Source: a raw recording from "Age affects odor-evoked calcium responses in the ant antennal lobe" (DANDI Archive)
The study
The authors image calcium in the antennal lobe of living clonal raider ants (Ooceraea biroi) and ask whether odour coding differs between young, nurse-like workers (about two weeks old) and older, forager-like workers (about two months old). Ants receive five general odorants or two alarm pheromones at 3% or 48%, or paraffin oil solvent.

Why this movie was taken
It is one of many recordings in that comparison, not chosen for what it shows. A 61-day-old clonal line B worker was given 3% propionic acid, a general odorant, triggered from 2.4 to 7.4 s. GCaMP6s (brighter when calcium rises) is in Orco-positive olfactory sensory neurons, whose axons end in the glomeruli. Two-photon imaging of the right lobe; up is lateral, right is anterior, though the picture may be rotated or mirrored. Top row: mean of 4 planes 25-70 µm deep; bottom: mean of 4 planes 85-130 µm deep, with separate contrast. Left: fluorescence; right: dF/F against the first 3 volumes (dark grey none, brighter a rise, black a fall). 40 volumes, 1.21 s apart, 0-47.18 s; pixels 0.385 µm. Glomeruli outside these planes are missed. Planes were aligned in x and y only; depth motion can cause flicker or mottling, and bleaching slow dimming.

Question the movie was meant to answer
Does calcium in the imaged glomeruli change around the odour, and if so where, when and for how long?

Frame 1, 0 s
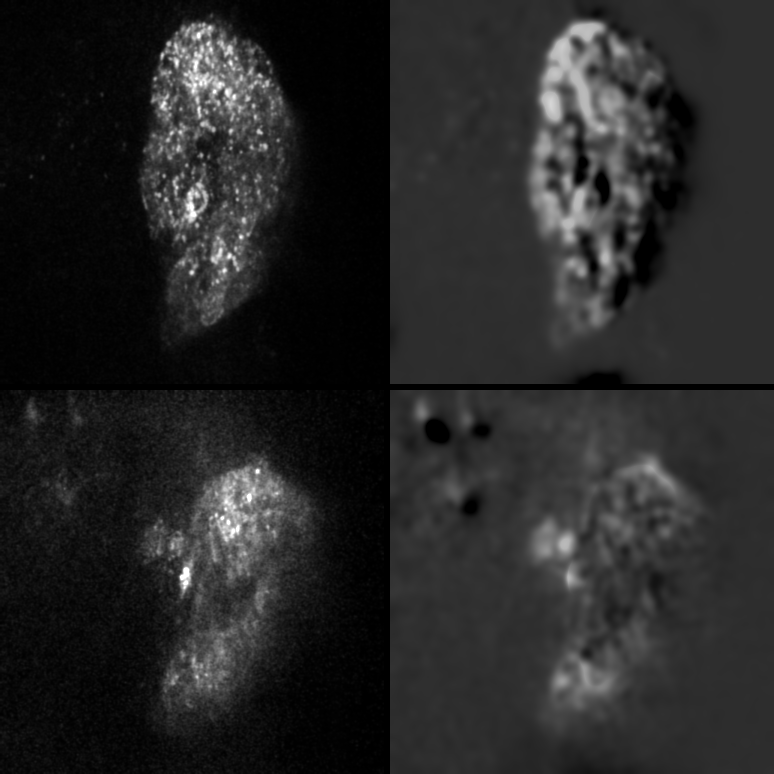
The antennal lobe is the ant's first olfactory relay. Odorants bind receptors formed with the co-receptor Orco on antennal sensory neurons, whose axons run through the antennal nerve into the lobe. In insects generally, axons carrying the same receptor converge on one glomerulus, where they synapse onto projection neurons and local interneurons. When spikes reach these terminals, voltage-gated channels admit calcium, so GCaMP6s here reports sensory input rather than the lobe's output. Propionic acid at 3% will test which glomeruli in this older, forager-age worker receive that input, and for how long; small carboxylic acids often drive ionotropic receptors in other insects, so the Orco-positive response could be sparse.

The lobe is now in its pre-odour state. Resting GCaMP6s fills the densely packed superficial terminals with bright puncta and outlines a few glomeruli, while the deeper planes show two dimmer territories and a small separate cluster beside them. The superficial dF/F is strongly mottled, with rises along one margin and falls along the opposite one, before any odour and within the baseline period itself. That paired pattern fits tissue displacement better than coordinated firing, although spontaneous activity cannot be excluded, especially in the small deep cluster, which is also raised.

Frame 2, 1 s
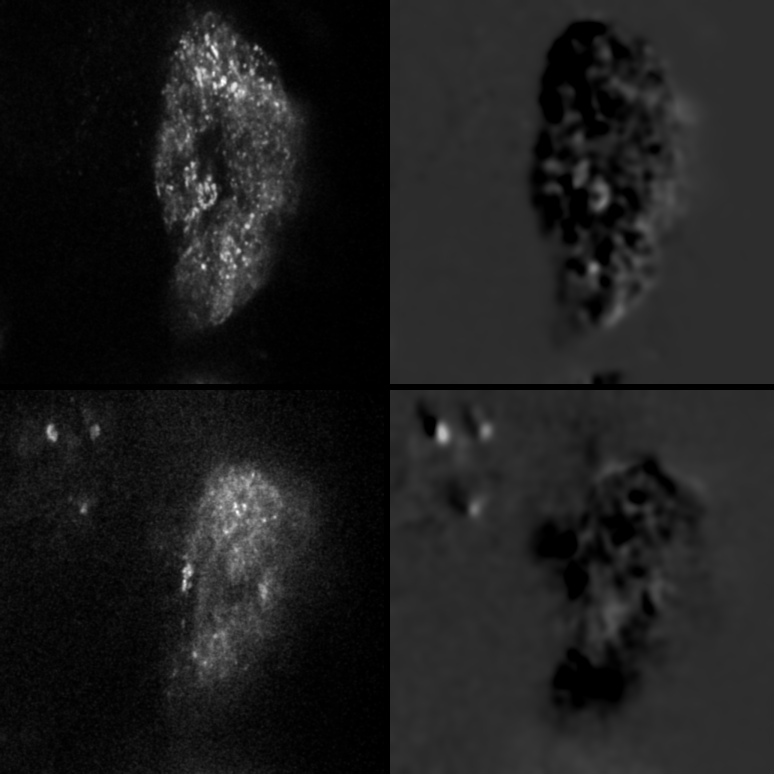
The whole lobe has moved in the living head, and this still precedes the odour, so nothing here can be a propionic acid response. The superficial neuropil's margin has pulled inward on the side that was raised, and dF/F there has flipped to a fall, while the opposite margin has turned weakly positive. The deeper sensory territories dim too, and the small cluster beside them has almost vanished even in raw fluorescence. Its terminals probably slid out of the imaged depths, since a calcium drop should leave some resting GCaMP6s signal. That weakens the earlier suggestion of spontaneous firing in this cluster.

Isolated spots away from the lobe also shift position, supporting tissue movement, perhaps driven by gut or head muscles or haemolymph pumping. Because both volumes contribute to the baseline, opposite signs are partly built in. The ring-outlined superficial glomerulus remains recognisable, but its slight rise is not separable from this motion.

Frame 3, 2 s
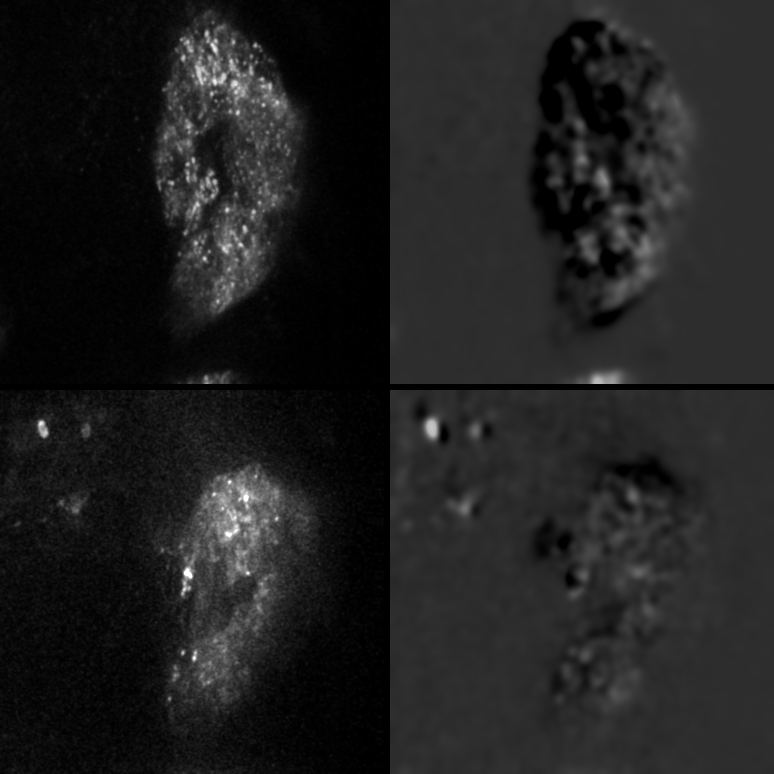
The odour valve is only just being triggered, so the sensory terminals have had little or no time to receive propionic acid, and they show no convincing response. The superficial lobe is instead still held in the displaced posture it took a second earlier: its resting GCaMP6s remains roughly a quarter below the 0 s level and its puncta still do not match that first picture. The deep territories have regained only part of what they lost. They look close to baseline in dF/F because this volume and the last one, both displaced, make up two thirds of the baseline. Losing and regaining signal together across separate territories fits displacement better than odour-evoked calcium, which should begin in particular glomeruli.

Other structures agree: the isolated deep spots have shifted again, the small cluster beside the deep lobe has not returned, and the superficial ring-like glomerulus has lost part of its outline. A bright patch at the picture's edge, beyond the lobe's medial end, has the shape of the lobe's own lateral tip. It was probably carried across the border when the shifted planes were aligned, so it is not separate labelled tissue. Any very early calcium rise in this volume would be partly subtracted.

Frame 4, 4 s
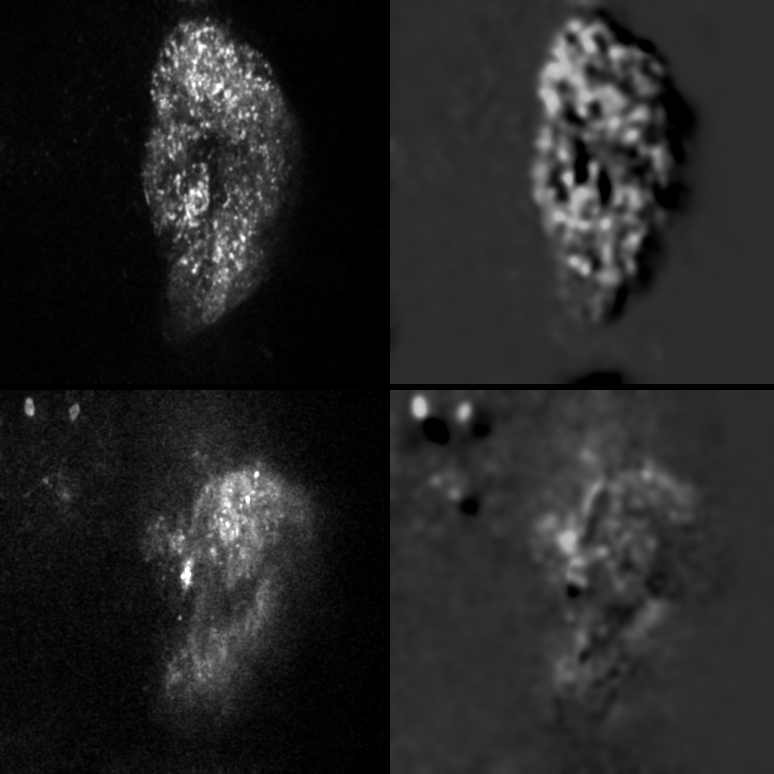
The sensory axons may now be receiving propionic acid, about 1.2 s after the valve trigger, but the lobe is snapping back from its displacement, and that hides any answer they give. The superficial puncta again resemble the 0 s picture, and the roughly one quarter of resting GCaMP6s lost at 1 to 2 s has returned. Superficial dF/F has therefore swung from falls to widespread fine rises, with the opposite margin strongly negative, because two of the three baseline volumes recorded the displaced lobe. The same paired pattern was present at 0 s, so it needs no odour. The isolated deep spots have jumped too, which odour-driven calcium cannot explain.

The ring-outlined superficial glomerulus is sharp and raised again, and the small cluster beside the deep lobe has reappeared. Both were visible before the odour, so they have probably slid back into the imaged depths, supporting the earlier reading of the cluster's loss. A calcium rise in their terminals could still be added to this. The deep territories show only patchy, weak changes, with no clear glomerular response. A signal that rises above its 0 s level and outlasts further movement would be better evidence.

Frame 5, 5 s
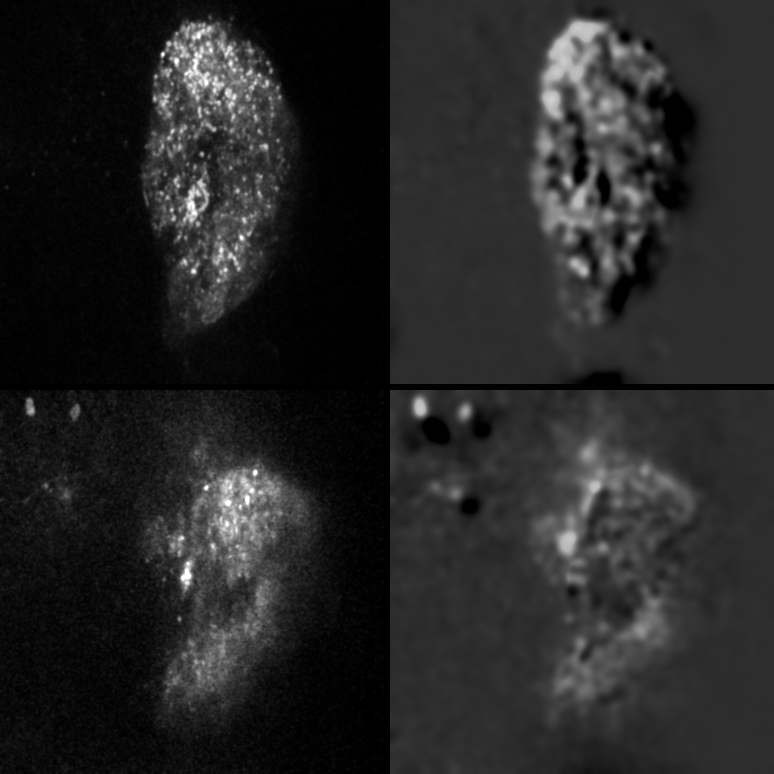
The superficial lobe has now almost fully regained its 0 s posture, about 2.4 s past the valve trigger, and the first rise worth testing as odour-evoked input is deep. The second deep territory, across the unlabelled gap, has brightened along its flank beside the gap by about a quarter in raw GCaMP6s, to above its 0 s level. If propionic acid is driving these axons, spikes would be loading their terminals with calcium, and GCaMP6s is slow enough to build over successive volumes. The compact rise at the probably lateral end of the superficial neuropil is different: it was just as strong at 0 s, before odour, so it reflects the displaced baseline rather than new input.

The isolated spots have kept their positions, so sideways movement has paused. Depth is less certain: those spots are slightly dimmer, and puncta have changed along the deep territory's edge. The superficial margin that was negative stays so, as it did at 0 s. The small deep cluster stays raised, as expected if it simply remains in view. The deep flank is a candidate response, not yet separable from a depth shift.

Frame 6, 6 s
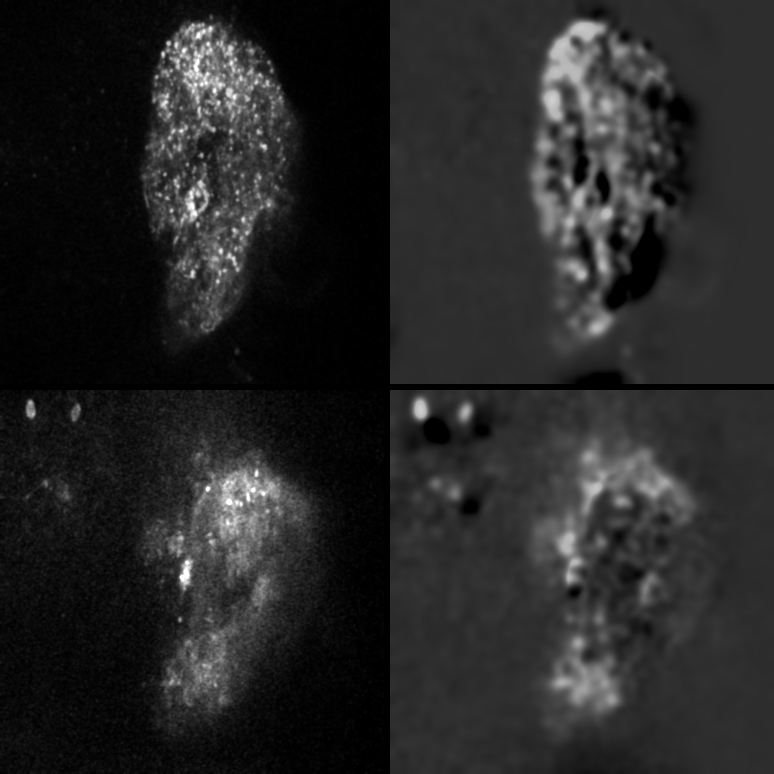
The lobe is deforming locally while propionic acid is still on, about 3.6 s after the trigger, so the sensory input remains hard to isolate. One flank of the superficial neuropil, toward the probably medial end, has become notched: its margin has moved in by about 5 µm, its resting GCaMP6s has fallen by roughly 40%, and dF/F has plunged. Labelled terminals have probably been pushed aside or out of depth rather than having lost calcium. The isolated spots stayed put, so their stillness at 5 s did not show that the lobe itself was still.

The deep flank candidate weakens: the second territory's broad rise has broken up, leaving a small patch near the gap. At its far end a stronger cluster appears, including a glomerulus-sized focus on the edge nearest the notch that has brightened by about 40% in one volume. This is the better candidate for input, although it sits beside the deforming flank. The first territory brightens along its outer rim while its interior dims, as a depth shift could produce. The superficial, probably lateral rise persists at the strength it had at 0 s, which argues against odour and for a baseline taken while the lobe was displaced.

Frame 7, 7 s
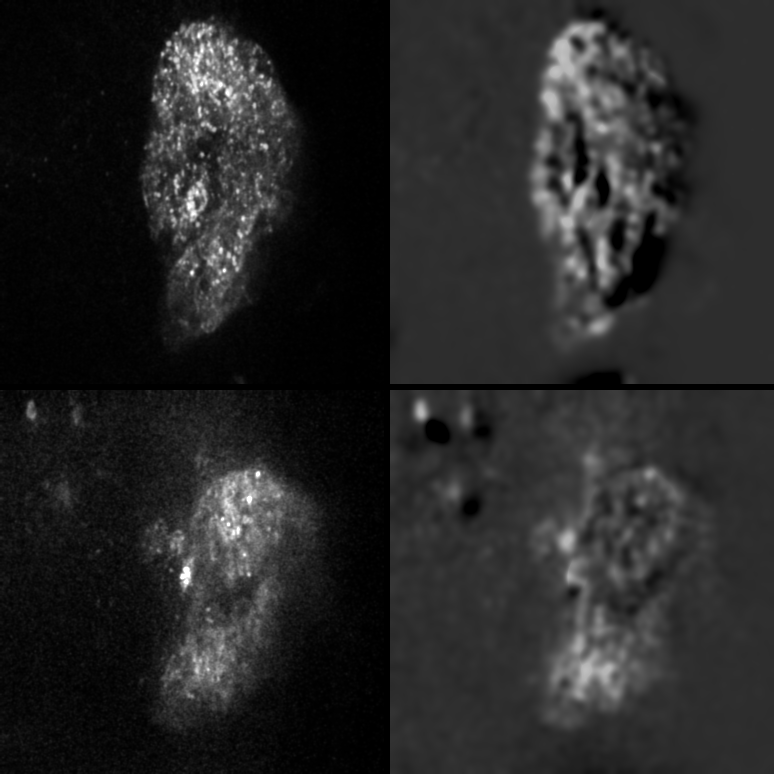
The deep neuropil has shifted in depth again, near the end of the odour pulse and about 4.9 s past the trigger, so the terminals' response to propionic acid is still masked. The first deep territory's bright rim has collapsed to a thin, broken edge, and its puncta form a different set. The isolated spots dim without moving sideways, as they would if sliding out of the imaged depths. This supports reading the rim at 6 s as displacement, because GCaMP6s should rarely lose calcium signal that broadly in one volume while odour is still on.

The second territory does the opposite: its far end stays raised and the rise spreads toward the gap, with brighter raw fluorescence. Sustained sensory input could produce this, making it the better deep candidate, but the same depth shift could bring in more labelled terminals. The superficial neuropil changes little. Its probably lateral rise has opened a small gap and weakened slightly, and the medial notch remains, consistent with lasting deformation.

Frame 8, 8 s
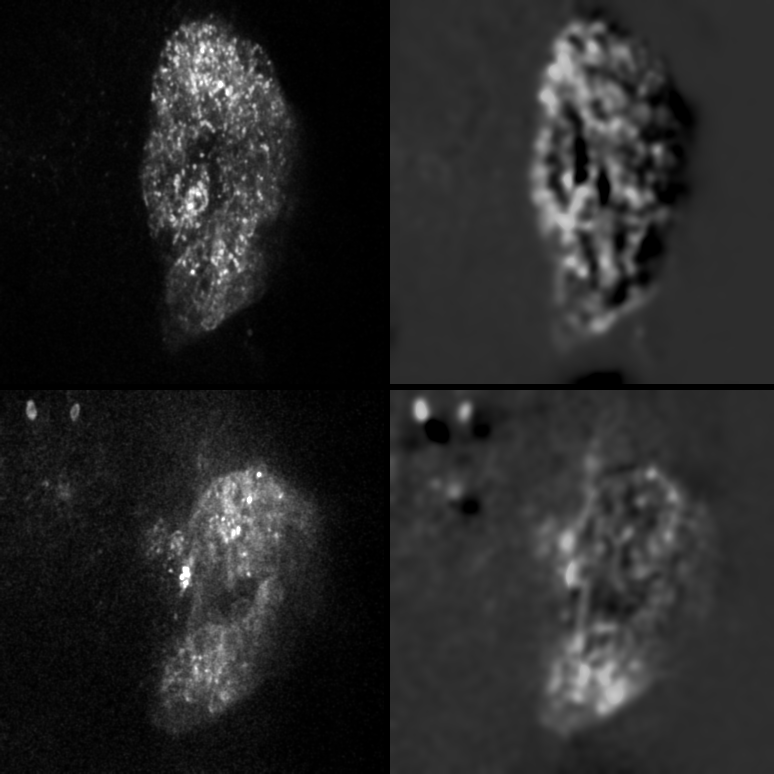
The lobe is relaxing partway back about 1 s after the valve closed, so terminal calcium from propionic acid could still linger, but tissue movement again dominates. The superficial neuropil has refilled its notched medial flank with faint resting GCaMP6s, its margin is back in place, and the deep dF/F loss there has shrunk to scattered patches. That supports displaced terminals rather than a calcium drop, and corrects my 7 s reading of a lasting deformation: the notch is reversible.

The deep tissue has also refocused. The isolated spots brighten in place, and the unlabelled gap regains crisp edges, so depth has probably shifted back or within-volume movement has eased. Through this change the second deep territory keeps its rise. The glomerulus-sized focus on its far edge, first bright at 6 s and weaker at 7 s, is now about one and a half times its 0 s level. Reappearing in the same place keeps odour-evoked input open. However, its jump within one volume coincides with the flank moving back beside it, and its puncta differ from those at 0 s, so newly exposed terminals could account for it. The superficial lateral rise persists in broken patches, slightly weaker than at 0 s.

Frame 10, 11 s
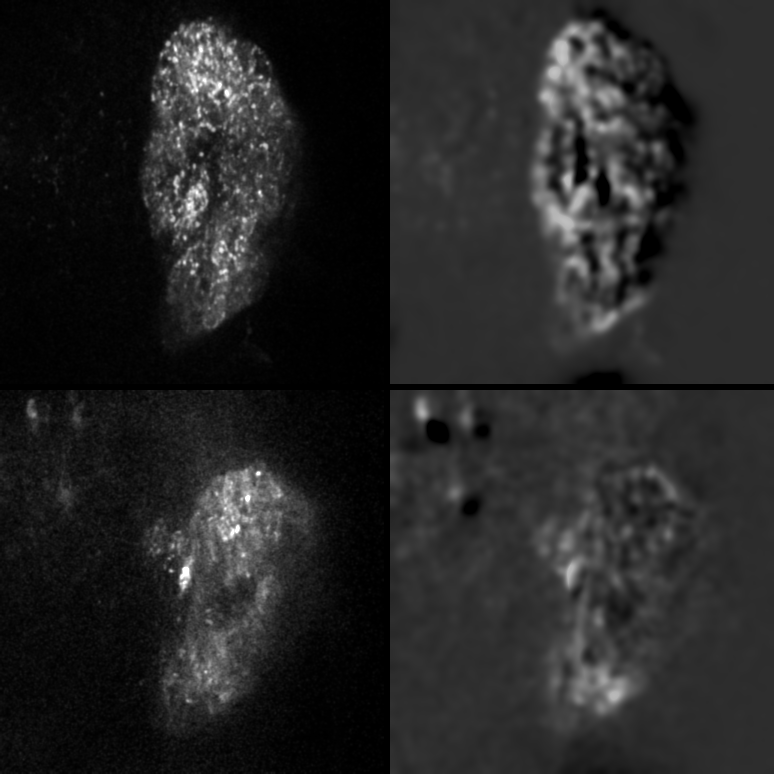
About 2 to 3.5 s after the valve closed, the deep lobe moves again, and little of the second territory's rise survives. At 10 s that rise spread as a broad, weak band along the flank toward the unlabelled gap; one volume later the band is gone and a smaller patch remains at the far end. The band's late appearance and abrupt loss fit displacement better than odour input, because GCaMP6s usually fades over a second or more. The isolated spots dim and smear, and the deep puncta blur into streaks, so the tissue probably moved in depth or during the volume.

The remaining patch holds the far-edge focus, the only part of the deep candidate to persist since 6 s. It dims at 10 s and partly brightens again at 11 s, after the odour has ended, which steadily clearing calcium would not do. Blurring or tissue sliding through focus could, perhaps on top of a real response. The superficial lateral rise barely changes. A sensory response could outlast the valve by several seconds, so this alone decides little, but the rise was already present at 0 s, which favours a displaced baseline. The ring-outlined glomerulus looks filled in, another sign of depth change.

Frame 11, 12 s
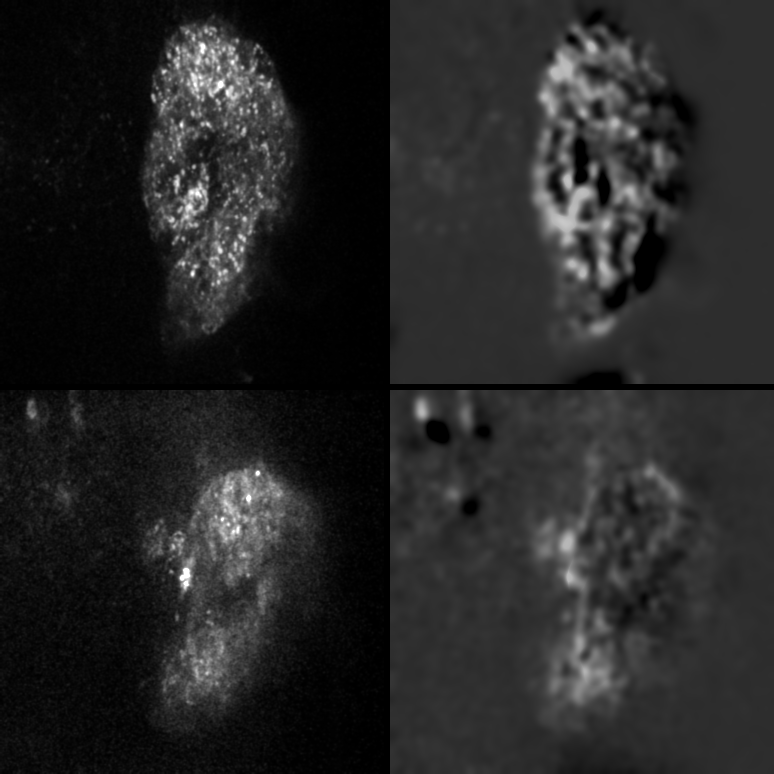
The lobe has deformed again about 4.7 s after the valve closed, repeating the movement seen during the odour. The superficial neuropil's probably medial flank is notched once more, its margin about 4 µm in, with resting GCaMP6s missing and dF/F strongly negative there. Because the notch returns without odour, it is probably a recurring body or head movement rather than a response of the sensory terminals to propionic acid.

The deep tissue moves with it. A thin rise follows the flank of both territories and crosses the gap between them, tracing a tissue border rather than a glomerulus. The small neighbouring cluster gains a compact bright spot as a ring of puncta sharpens in raw fluorescence, so its terminals have probably come into focus, although late calcium entry cannot be excluded. On the second territory's far edge, the glomerulus-sized focus has fallen back to its 0 s level in one volume, and the remaining rise is more diffuse. Calcium clearing could end there, but the fall coincides with the notch beside it, so movement may have carried the focus out of view. The focus began and ended around the odour, yet its course cannot be separated from the deformation.

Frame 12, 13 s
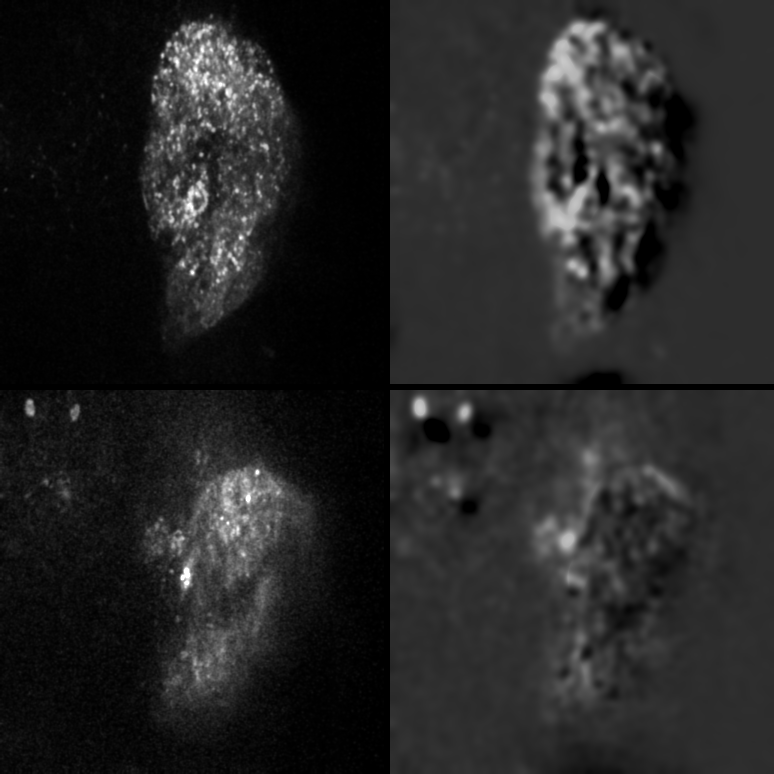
The lobe is settling again about 6 s after the valve closed, and the last deep candidate for a propionic acid response has nearly gone. The second territory's rise has broken into a thin strand with dark pits within one volume, just as the isolated spots sharpen from smears into compact outlines. A loss tied to refocusing fits displacement; calcium clearing from sensory terminals should fade more evenly, though it could contribute. The rise that crossed the gap has also mostly faded, supporting its reading as a tissue border.

The small neighbouring cluster keeps its compact spot while its raw puncta hardly change, so it has probably stayed in focus rather than received new input. Superficially, the ring-outlined glomerulus has regained its dark centre, and faint GCaMP6s refills the medial notch. Rises are now more continuous along one long margin while the opposite margin falls further. The lobe's raw puncta now closely match their 0 s arrangement, so this pairing again reflects a baseline recorded while the lobe was displaced, rather than odour-activated terminals.

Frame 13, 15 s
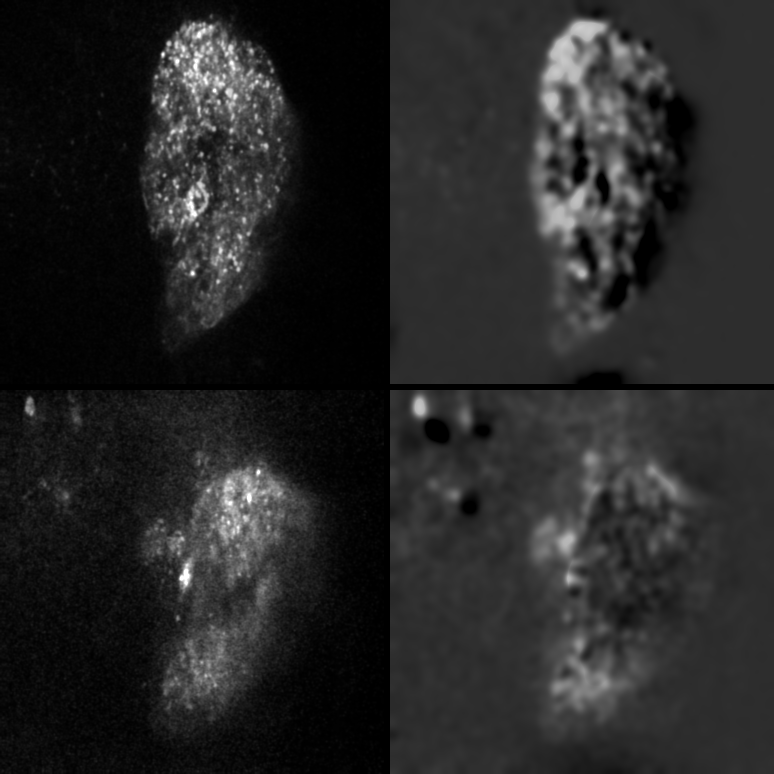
The sensory terminals at the far end of the second deep territory brighten again about 7 s after the valve closed, in a region where the rise had nearly gone one volume earlier. Propionic acid input should be declining by now, so a rebound fits labelled neuropil moving back into the imaged depths better than lingering terminal calcium, although delayed or spontaneous firing could contribute. Raw GCaMP6s there is broader and brighter, including a weaker return on the far edge where the focus stood during the odour, while one isolated spot fades to a smear and its neighbour stays compact. The tissue is probably moving unevenly. A return without odour undercuts my 8 s suggestion that the focus kept odour input open.

The small neighbouring cluster keeps its compact spot at nearly the same strength. Superficially, the probably lateral rise becomes more solid, returning to its 0 s strength instead of decaying, with the opposite margin still strongly negative. That again points to the displaced baseline rather than a fading odour response.

